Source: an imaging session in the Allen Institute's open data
# Cells that fire when the stripes go away: two depths in layer 2/3 of mouse visual cortex

Near the top of this mouse's primary visual cortex, some of the most active excitatory neurons were active when there was nothing to look at. Drifting stripes shut them down, and they came back in the grey pause before the next pattern. About half of them were far more active in that pause if the mouse was running. A tenth of a millimetre deeper, such cells were several times rarer. There the neurons behaved more as textbooks describe: stripes drove them, and running strengthened the response.

Layer 2/3 is often treated as one stage of processing. In this session its upper and lower parts differed in what excited them, in how fine a pattern they preferred, and in what locomotion did to them.

## The circuit and the experiment

Primary visual cortex (V1) receives the eye's signals through the thalamus, mainly in layer 4. Excitatory cells in layer 2/3 combine that input with local inhibition and with long-range signals about movement and arousal, then pass the result to other cortical areas. Their wiring is known to change with depth. Lower cells receive more input from layer 4, while upper cells draw a larger share from within their own layer (Weiler and colleagues, Cerebral Cortex, 2022).

The mouse was a 139-day-old female whose Cux2-lineage excitatory neurons made the calcium indicator GCaMP6f. A two-photon microscope followed 781 cell bodies for 68 minutes, about 11 times a second. They lay at four sites in V1, each imaged at two depths: 415 "upper" cells at 135–156 µm and 366 "lower" cells at 239–263 µm. The lower tier lies near the border with layer 4, which Cux2 also labels, so it may include some layer 4 cells. "Activity" below means firing inferred from calcium signals, and ΔF/F is the fractional change in fluorescence.

The mouse was head-fixed on a running disc, with no task or reward. She first saw ten minutes of small striped patches. Then came 1,500 large drifting gratings, each lasting 1 s and followed by 1.25 s of grey. These combined four orientations, each drifting one way, five levels of stripe fineness (0.02–0.32 cycles per degree) and five drift rates (1–15 Hz). She ran for about half of the grating period, typically at 22 cm/s. Her running did not control the display.

Stimulus times are placed one second earlier than logged, because otherwise both the cells and the mouse would appear to react to randomly ordered gratings before seeing them. The gratings' large size and the grey of the blank screen are assumed rather than recorded. Pupil size and eye position were not available.

The basic responses were ordinary. Of all cells, 77% distinguished among the gratings and 47% among patch positions. Well-defined receptive fields were about 18° across, and each site represented its own part of the screen.

## 1. Gratings suppress one upper cell in nine

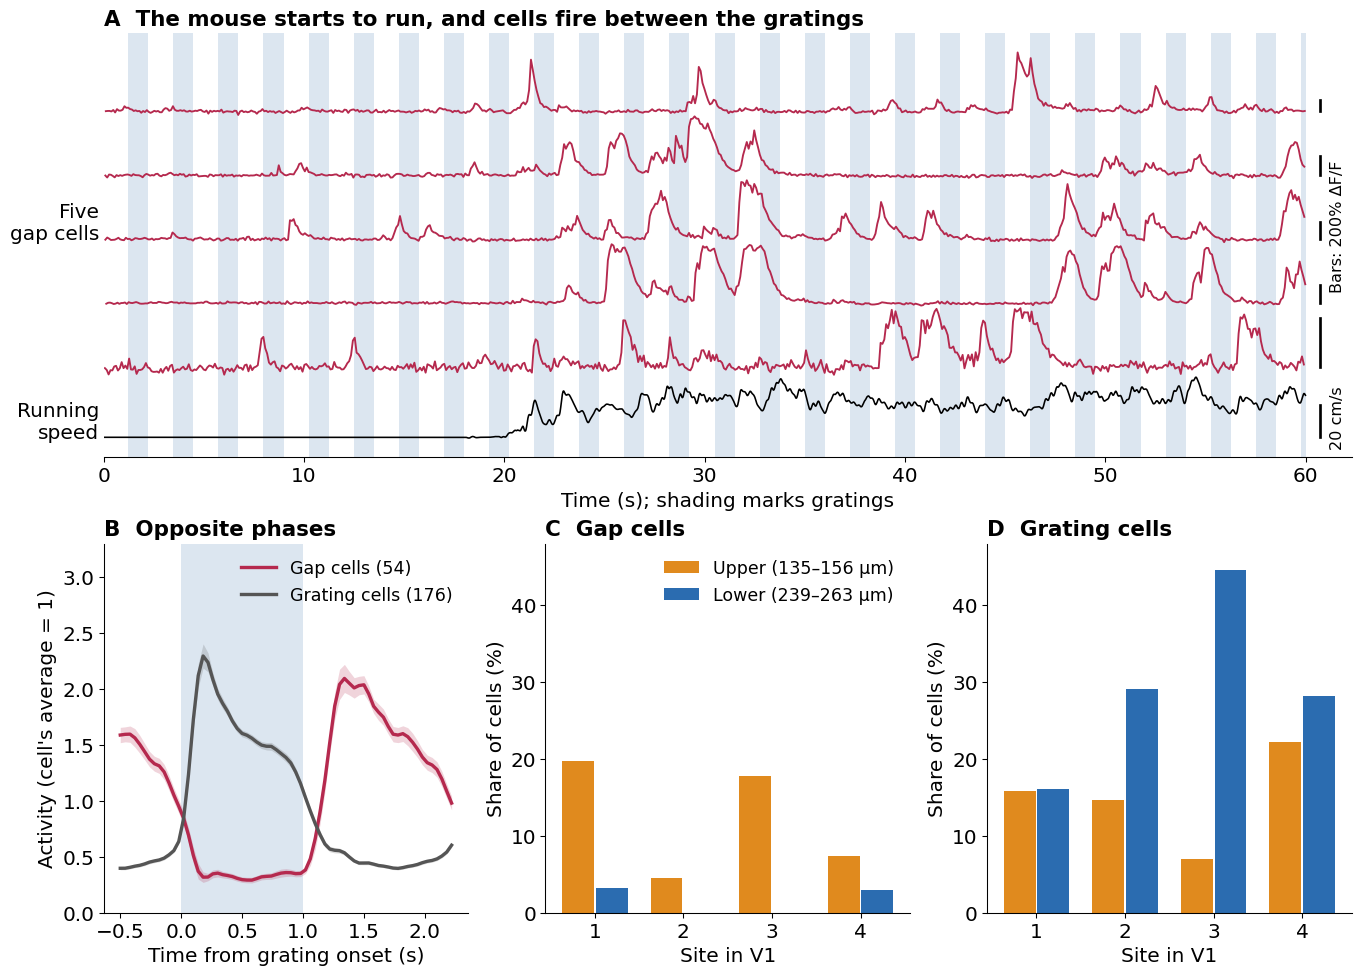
Fifty-four neurons were reliably at least twice as active in the grey pauses as during the gratings. I will call them gap cells. They made up 11.6% of upper cells but only 1.6% of lower cells, and the upper tier had more at all four sites (panel C). This strict count requires the effect to show in raw fluorescence too, where the glow of surrounding tissue can mask it; without that demand the shares were 14% and 4%. Their mirror image, cells at least twice as active during gratings, made up 16% of upper and 30% of lower cells (panel D).

A grating cut the typical gap cell to 19% of its activity on grey, within about 0.2 s. The calcium signals in panel A trail into the shaded periods because they decay slowly, and the fall in panel B seems to begin early because inferring firing blurs time. The suppression was broad: every combination of fineness and drift rate held the group to between 11% and 42% of its grey level. After the grating ended, the cells were halfway to their peak in about 0.2 s. Most then stayed active, keeping about 80% of their early level in the second half of the pause.

These few cells carried a lot of weight. The 48 upper gap cells produced 59% of all the activity measured in the upper tier during the pauses, and the ten most active alone produced 42%. At two of the four sites they were strong enough to make the upper population as a whole quieter during gratings than on grey. The lower population was more active during gratings at every site.

The suppression was just as deep on trials that played no part in choosing the cells, and 47 of the 54 cells still showed it when only their large, unmistakable calcium transients were counted. Gap cells were about the same size and brightness as their neighbours.

The probable mechanism is broadly tuned inhibition acting on a cell that has some other, steady source of excitation. Other work in this cell class shows that layer 2/3 holds many neurons preferring low contrast. In that work, somatostatin interneurons responded best to high contrast, whereas VIP interneurons, which inhibit them, were suppressed by it (Millman and colleagues, eLife, 2020). A grating could therefore switch inhibition on, and grey could release it. No interneurons were recorded here, so this is an inference.

## 2. Running excites half of the gap cells, but only on grey

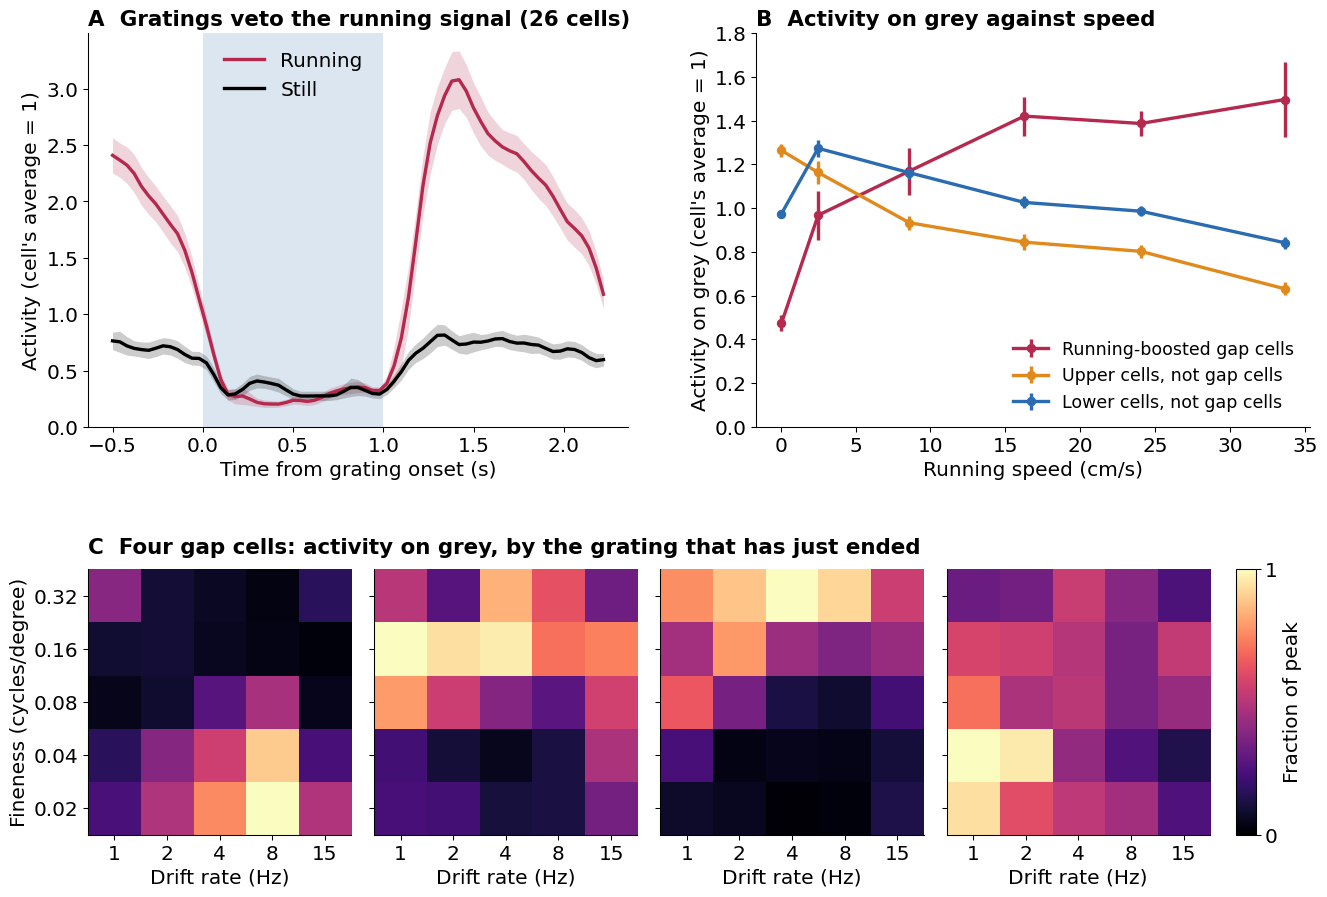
Twenty-six gap cells, including seven of the eight most active, were significantly boosted by running. On grey, running raised their activity a median 2.6-fold. During gratings it did almost nothing, with a running-to-still ratio of 0.9 (panel A). The visual stimulus held the cells near silence in either state.

Their neighbours went the other way. Running lowered the grey-screen activity of other upper cells with clear signals to 61% of its resting value, while lower cells were unchanged on average (panel B). Twelve gap cells also preferred stillness, falling to about a third during running. Running thus concentrated the upper tier's activity into a small set of neurons. Gap cells supplied 41% of it in the pauses when the mouse was still and 69% when she ran.

Gratings often made the mouse slow down, but that does not explain the silence. On 296 trials in which she held or increased her speed, gratings still cut the boosted cells to 16% of their grey level. Nor did the cells need a grating to have just ended. In the last minute of the session, after the gratings had stopped, she ran for 33 s. Nearly all the boosted cells were more active then than when she ran in front of gratings, typically several times more. They reached only 58% of their level in the short pauses, so a recent grating seems to add to the drive.

Excitation by running combined with inhibition by visual motion is the proposed recipe for a "negative prediction error" neuron, which fires when movement fails to produce the expected visual flow (modelled by Hertäg and Sprekeler, eLife, 2020). These cells fit that recipe, and they appeared without any coupling between wheel and screen in this session.

The fit has limits. A precise error signal should grow with running speed. The group's activity levelled off at about 15 cm/s, and within running periods individual cells had no consistent relation to speed. Contrast and motion also vanished together when a grating ended, so the cells may simply prefer a blank screen. Others have shown that ordinary visual preferences, amplified by running, can imitate error signals (Muzzu and Saleem, Cell Reports, 2021). This session cannot decide between the two accounts.

## 3. Activity in the pause reports what has just disappeared

The grey screen was always the same, yet 27 of the 54 gap cells responded to it differently depending on the fineness and drift rate of the preceding grating. One fired mainly after coarse, fast stripes, another after fine stripes, and another after coarse, slow ones (panel C above). Such cells were typically 3.7 times more active after their best gratings than after their worst, measured on independent trials. Different cells had unrelated preferences. Only ten cells depended on the orientation of the preceding stripes.

From the gap cells alone, the preceding combination of fineness and drift rate could be identified on 18% of trials, where chance is 4%. Between 0.7 and 1.2 s after the grating had gone, the figure was still 11%. The trace was not unique to gap cells: the other 700 or so neurons together did about as well. It did not outlast the next stimulus, since only one gap cell reflected the grating before last. It was not a leftover calcium signal, because the pattern across gap cells during a grating did not predict their pattern afterwards. It also survived allowing for changes in running speed.

So the suppression is broad, but the recovery is selective. A simple rebound would predict the biggest response after the deepest suppression. Activity during and after a grating was instead almost unrelated (correlation about +0.1), although calcium cannot reveal how strongly a silent cell is inhibited. My guess is that each gap cell receives tuned excitation that is masked during the grating and outlasts the inhibition. Adaptation of tuned inhibitory inputs, or an after-effect inherited from the retina or thalamus, could give a similar result.

## 4. Upper cells prefer coarser stripes and respond poorly to large gratings

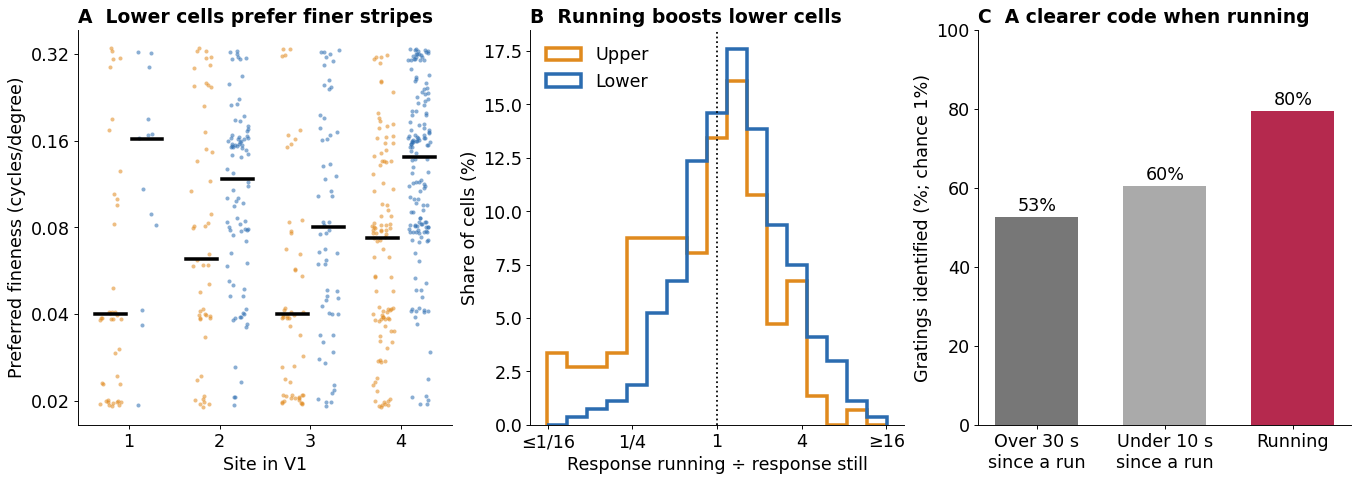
Among cells that gratings excited, the median preferred fineness was 0.05 cycles per degree in the upper tier and 0.12 in the lower (panel A). One light and one dark stripe together would span about 20° for an upper cell and 8.5° for a lower one. The difference had the same sign at all four sites and was individually significant at three. It held during both running and rest. Preferred drift rates were similar, at 2.7 and 2.2 Hz.

More lower cells were tuned at all, 87% against 68%. That agrees with a reported rise in responsiveness with depth (O'Herron and colleagues, eNeuro, 2020), though two of the upper fields here also gave weaker signals.

The upper tier was not simply unresponsive. A small, well-placed patch raised the average upper cell's fluorescence by 3.3% within 0.35 s. A large grating with the same stripes and drift changed it by −0.6%, a dip owed to the gap cells; the other upper cells averaged +0.1%. In lower cells the figures were 4.2% and 1.4%. Enlarging the stimulus therefore reduced the average early response below and nearly erased it above. The mouse rarely ran during the patches, but the contrast held when only still trials were used. This looks like surround suppression, although patches and gratings were shown in separate blocks.

Both results fit the known wiring. Stronger input from layer 4 could give lower cells fine spatial detail and enough drive to withstand inhibition from the surround. Upper cells, pooling more from their neighbours, would lose both.

One field stood apart. In the upper tier at site 1, which viewed the upper part of the screen, 61% of excited cells preferred 8 or 15 Hz, against 24% everywhere else. It could be a local specialisation for fast motion. However, its receptive fields were also offset by about 20° from those of the field beneath it, so I would not generalise from it.

## 5. Running sharpens the code with little change in total activity

Running is well known to amplify responses in mouse V1. Here that held only in the lower tier (panel B above). Among 267 lower cells with clear signals, responses to preferred gratings grew a median 1.37-fold, with 50 cells significantly enhanced and 11 reduced. Among 149 upper cells the median was 0.89, with 23 enhanced and 26 reduced. The lower tier gained more at every site, though its boost shrank from about 1.5-fold to 1.2-fold between the halves of the session. A cell's preferred fineness did not predict its gain.

While gratings were on, the summed activity of all cells during running was within a few per cent of that at rest, or 12% higher if only large transients were counted. Yet the population identified which of the 100 gratings was on screen in 80% of running trials and only 56% of still trials. Even the upper tier improved, from 38% to 57%, despite gaining no response strength. With equal, smaller numbers of trials for each state, the whole population scored 60% and 36%. The advantage belonged mostly to running itself: within ten seconds of a run, accuracy was already down to 60% (panel C above).

At rest, the mesh of axons and dendrites around the cells fluctuated much more, with 2.4 to 6.2 times the power at 2–5 Hz. Removing the fluctuations shared between cells did not close the gap in accuracy, however. Individual lower cells became more dependable during running, when the stimulus explained 16% of their trial-to-trial variation, against 9% at rest. This supports the proposal that running improves coding through the reliability of single neurons (Christensen and Pillow, Nature Communications, 2022). Arousal is a likely contributor, and steadier gaze could be another. Neither was measured.

## 6. Coarse stripes slow the mouse and fine stripes speed her up

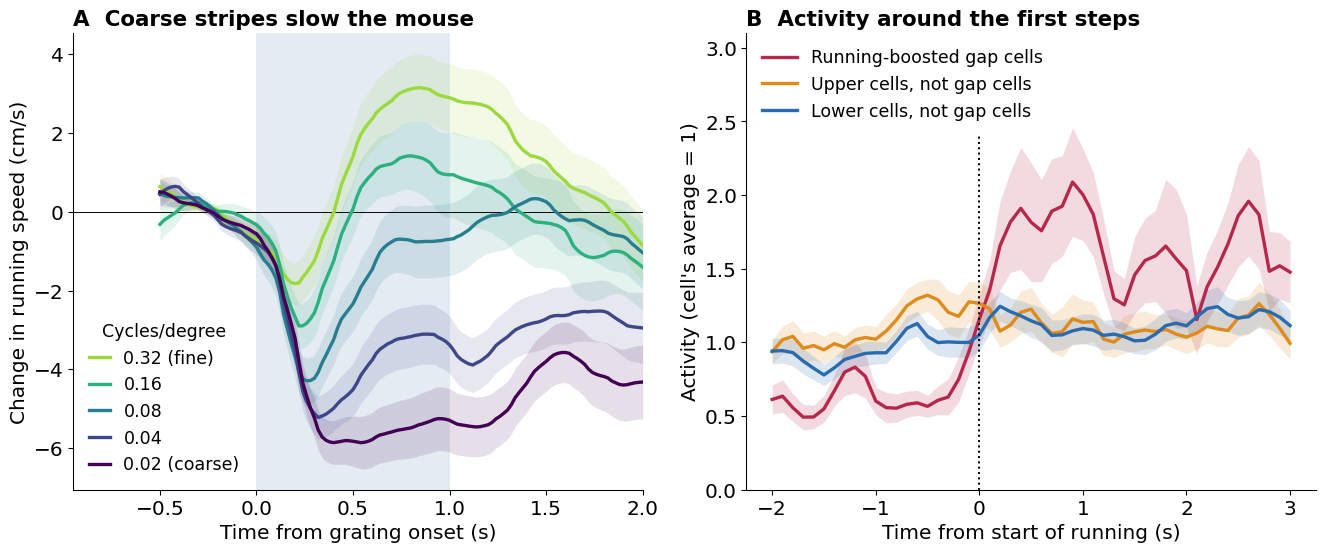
Although nothing was asked of her, the mouse reacted to the gratings. When she was running, their onset produced a dip in speed that was deepest after about 0.3 s. What followed depended on the stripes (panel A). In the second half of the grating she was 5.5 cm/s slower for the coarsest pattern, a 24% drop, and 2.7 cm/s faster for the finest, a 12% rise. The three intermediate patterns fell in order between them.

The speeds diverged about a quarter of a second after onset. Orientation made no difference and drift rate made little. The reaction did not habituate: braking to the coarsest stripes was 4.8 cm/s early in the session and 7.7 cm/s late.

The recorded cells gave no sign of deciding how hard she braked. Once the stimulus and her prior speed were accounted for, their activity before the grating or in its first 0.2 s did not predict the change in speed. A subcortical reflex to large, abrupt changes in light, perhaps through the superior colliculus, is a reasonable guess. Whatever the route, running and vision were not independent even in this passive setting.

## 7. Gap cells switch on with the first steps

Across 63 starts from standstill, the running-boosted gap cells tripled their activity as the mouse got moving (panel B above). They showed no significant rise 0.3–0.9 s before the wheel turned, so their drive seems tied to locomotion itself.

The other cells stirred slightly in that earlier window. Their activity was about a quarter higher than a second before, similarly in both tiers, and rose in 38 of the starts. About half of this was recovery from a preceding lull, and the level reached was not reliably above ordinary stillness. A change in arousal or posture before the first step could explain it, but the effect is too weak to establish a separate, earlier signal.

## What this adds up to

In this mouse, lower layer 2/3 reported the pattern on the screen, in finer detail and more strongly during running. Upper layer 2/3 held cells that preferred coarse stripes and that large stimuli drove poorly, together with a small, very active minority that signalled the pattern's absence. Many of that minority also carried whether the animal was running and what it had just seen.

These are observations from one animal on one day. Two depths cannot distinguish a sharp boundary from a gradient, and the anatomical work cited above favours a gradient. The most direct next test would be to stop a grating's motion while keeping its contrast. Cells that prefer a blank screen should then stay silent. Cells that fire could be signalling missing visual flow, provided they do not simply prefer slow or stationary stripes.

